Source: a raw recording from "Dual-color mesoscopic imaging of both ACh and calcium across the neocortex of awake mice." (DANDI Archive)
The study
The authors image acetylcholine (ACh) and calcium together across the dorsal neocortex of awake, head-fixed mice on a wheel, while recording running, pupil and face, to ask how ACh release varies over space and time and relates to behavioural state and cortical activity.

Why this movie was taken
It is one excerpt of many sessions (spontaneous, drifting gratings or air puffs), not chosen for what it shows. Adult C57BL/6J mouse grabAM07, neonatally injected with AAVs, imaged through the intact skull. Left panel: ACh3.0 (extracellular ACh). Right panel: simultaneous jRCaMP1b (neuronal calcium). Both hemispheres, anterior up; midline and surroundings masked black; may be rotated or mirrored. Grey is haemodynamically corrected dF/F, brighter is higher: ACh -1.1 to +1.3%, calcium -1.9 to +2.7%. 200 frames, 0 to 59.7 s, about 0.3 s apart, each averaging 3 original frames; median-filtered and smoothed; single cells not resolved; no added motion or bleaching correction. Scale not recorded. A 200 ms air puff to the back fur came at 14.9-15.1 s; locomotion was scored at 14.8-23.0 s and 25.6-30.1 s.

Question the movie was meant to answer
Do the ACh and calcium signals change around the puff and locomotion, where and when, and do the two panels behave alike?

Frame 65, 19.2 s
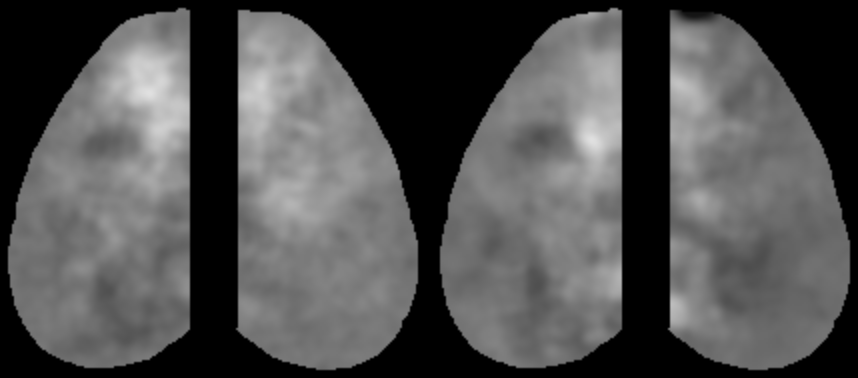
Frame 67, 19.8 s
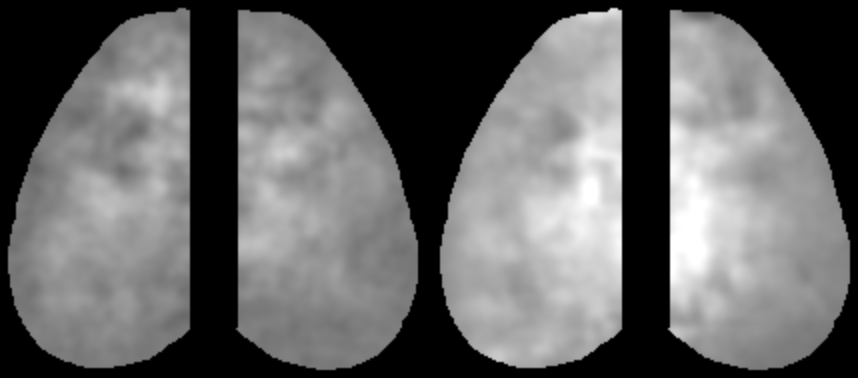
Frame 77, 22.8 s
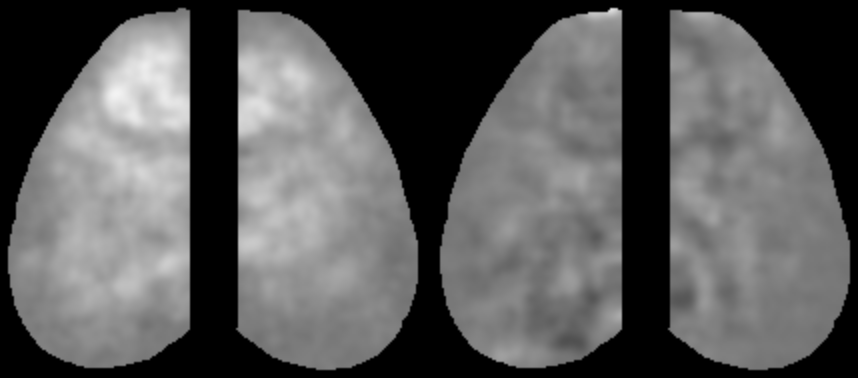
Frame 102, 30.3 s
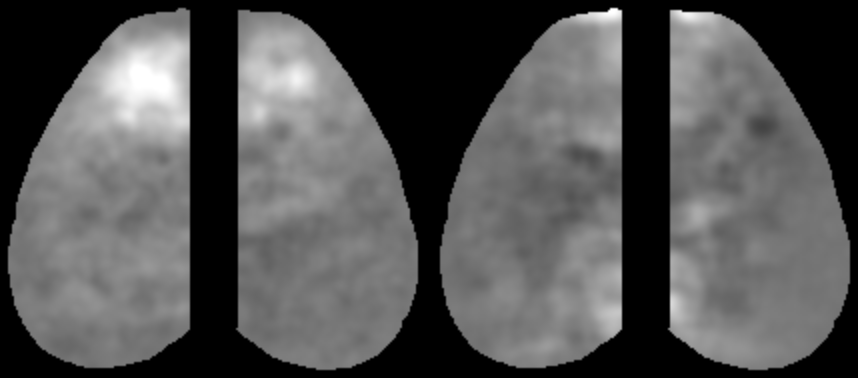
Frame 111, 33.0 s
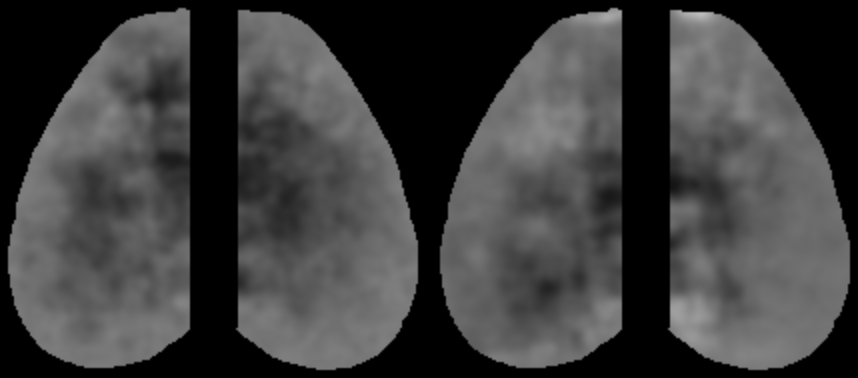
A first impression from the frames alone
Frontal ACh is held high through the pause between runs and is strongest just after the second run stops. Seen: paired anteromedial ACh foci are bright at 22.8, 23.7, 25.5, 27.0, 30.3 and 30.6 s. They span the scored pause (23.0-25.6 s) and are strongest at 30.3 s, just after running ends. Frontal calcium stays near or below baseline, and central and posterior ACh comes and goes independently. At rest the same tissue is the ACh trough. Established: cholinergic axons remain active during walking and arousal. Inference: frontal tone may follow a lasting arousal or readiness state rather than movement itself, through a subset of basal forebrain neurons that project there. A slow blood-volume residue after running is the main alternative.

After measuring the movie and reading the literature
Frontal acetylcholine sometimes outlasts running by seconds
In one mouse the acetylcholine signal at the front of the cortex stayed high after 3 of 8 run stops (one of them with the wheel still creeping) and fell within a second after the other 5, as it did after the one stop seen in a second mouse; the cause was not tested, though unscored movement such as whisking is the likeliest.

The cause of this signal could not be tested: face movement, the raw control channel and an inert sensor are not in the movies. What can be said is when frontal ACh holds.

In this clip it held at 2 of 2 stops. Frontal ACh averaged +0.43% in the first run, +0.63% in the pause, +0.60% in the second run and +0.67% for the next 1.5 s, then reached rest (about -0.5%) by 33.3 s; central ACh had already fallen to -0.18%. The patch is bilateral and compact, in probable secondary motor cortex, and box placement does not matter.

Over all movies the hold appears at 3 of 9 stops: 3 of 8 in this mouse, 0 of 1 in another. At one of the three the wheel was still creeping. So it is not a regular feature of stopping.

Two parts of the first reading need correction. The end of run 2 is not a unique maximum; only its contrast with central ACh is exceptional (2 of 200 shifts, against 15 of 200 for the pause). And frontal calcium is not at baseline but about 0.8% above its own rest. It is a loose partner, though: at one stop calcium stayed at 0.71 of its run level while ACh fell to 0.15.

For cause, I favour unscored movement, at about 45%. Whisking outlasts walking by about 1-3 s with variable offset, and cholinergic axons follow it (PMC10238096, a check, the nearest paper opened). Anterior M2 calcium also rises further during spontaneous stopping. One hold, lasting about 8 s, is longer than that.

Arousal is a stronger rival than I first allowed. With wheel speed removed, frontal ACh still correlates with pupil in all four running movies, more than central ACh does. All three holds fall within about 16 s of an air puff, and none of the six prompt falls does. Yet a puff without running left no frontal hold in rec_16120115 and only a weak one, smaller than central, in rec_16120131, and ACh fell promptly with the pupil at 394% of median in one mouse and at 173-290% in this one.

Averaging and smoothing cannot make a two-second frontal hold, but the haemodynamic correction might. A bright calcium rim falls at about the same time, and correlates with frontal ACh at 0.76 and 0.75 in two movies but 0.21 and 0.09 in two others. Slow sensor kinetics are excluded.

The source paper could not be opened. What is left as new is that the hold can be frontal while central ACh falls, in one mouse.

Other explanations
Lasting arousal, pupil-indexed or evoked by the puff (about 25%). For: partial correlation of frontal ACh with pupil given wheel is 0.75, 0.25, 0.43 and 0.31 in the four movies with running, above central ACh in 4 of 4 (0.18, -0.17, -0.42, -0.38; 20 autocorrelated bins each). All 3 holds come within about 16 s after a puff, while all 6 falls come more than 30 s after one or in a session without puffs. Slow cholinergic decay tracking pupil after running is published. Against: pupil size does not sort the stops (falls at 394% and 173-290% of session median, holds at 120-221%; scaling differs by session). A puff without running gave no frontal hold in rec_16120115 and only 0.40 of peak, less than central (0.61), at 1.5-3 s in rec_16120131. Frontal ACh ends within about 1 s (31.8-33 s) as pupil shrinks slowly.
Residual blood-flow or brain-motion signal (about 20%, perhaps a part). For: both channels share one correction and both show the hold; the calcium rim is raised and falls with it; frontal ACh-rim correlation is 0.76 and 0.75 in two movies; in two-photon imaging a large fraction of GRAB responses was explained by activity-independent GFP signal. Against: that correlation is only 0.21 and 0.09 in this mouse's other two movies; 5 of its 8 stops leave no hold; the rim rises about 19.5 s, well after frontal ACh.
Chance, or a region with larger ACh swings (about 7%): frontal ACh is the most variable ACh area here, and the pause contrast is matched at 15 of 200 shifts.
Slow sensor or clearance (about 3%): brief frontal transients halve in 0.3-0.6 s.

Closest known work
Nearest, opened: PMC10238096. Whisker movement persists about 1-3 s after walking with variable offset, and cholinergic axons across dorsal cortex, including putative secondary motor, fall over 1-2 s after whisking ends. Same: time scale and variability. Left as new: that the post-run hold can be frontal while central ACh has fallen, in one mouse.
PMC5105162 (opened): cholinergic axons in V1/A1 decay slowly with pupil after running. Sensory cortex, average over many bouts; here frontal and variable.
PMC11281783 (opened): V1 cholinergic axons as a binary locomotion signal; it cites the source as finding facial movement a better predictor of cholinergic activity than locomotion in much of dorsal cortex under some conditions.
PMC10120783 (opened): calcium rises further in anterior M2 during spontaneous stopping; calcium only.
PMC13251989 (opened): sound-evoked prefrontal ACh largely explained by arousal and movement.
PMC12119086 (opened): haemodynamic share of GRAB signals.
PMC10661869 (source): not openable.

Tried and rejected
Rejected: slow sensor kinetics (brief frontal transients halve in 0.3-0.6 s); pupil size as sufficient (prompt falls with large pupil); puff alone as sufficient (no hold in rec_16120115); frontal ACh as a mere copy of the calcium rim (r 0.21 and 0.09 in two of four movies); saturation; dependence on box placement. Not rejected: puff followed by running, pupil as a partial factor, partial blood-flow residue. Withdrawn from my first draft: that ACh and frontal calcium fall together as a rule (one stop contradicts it), and that four prompt falls were in this mouse (it is five). Retained fractions for central ACh at 8.5 s in rec_16120120 and 47.7 s in rec_16120124 are unstable (run elevation near zero) and were not used.

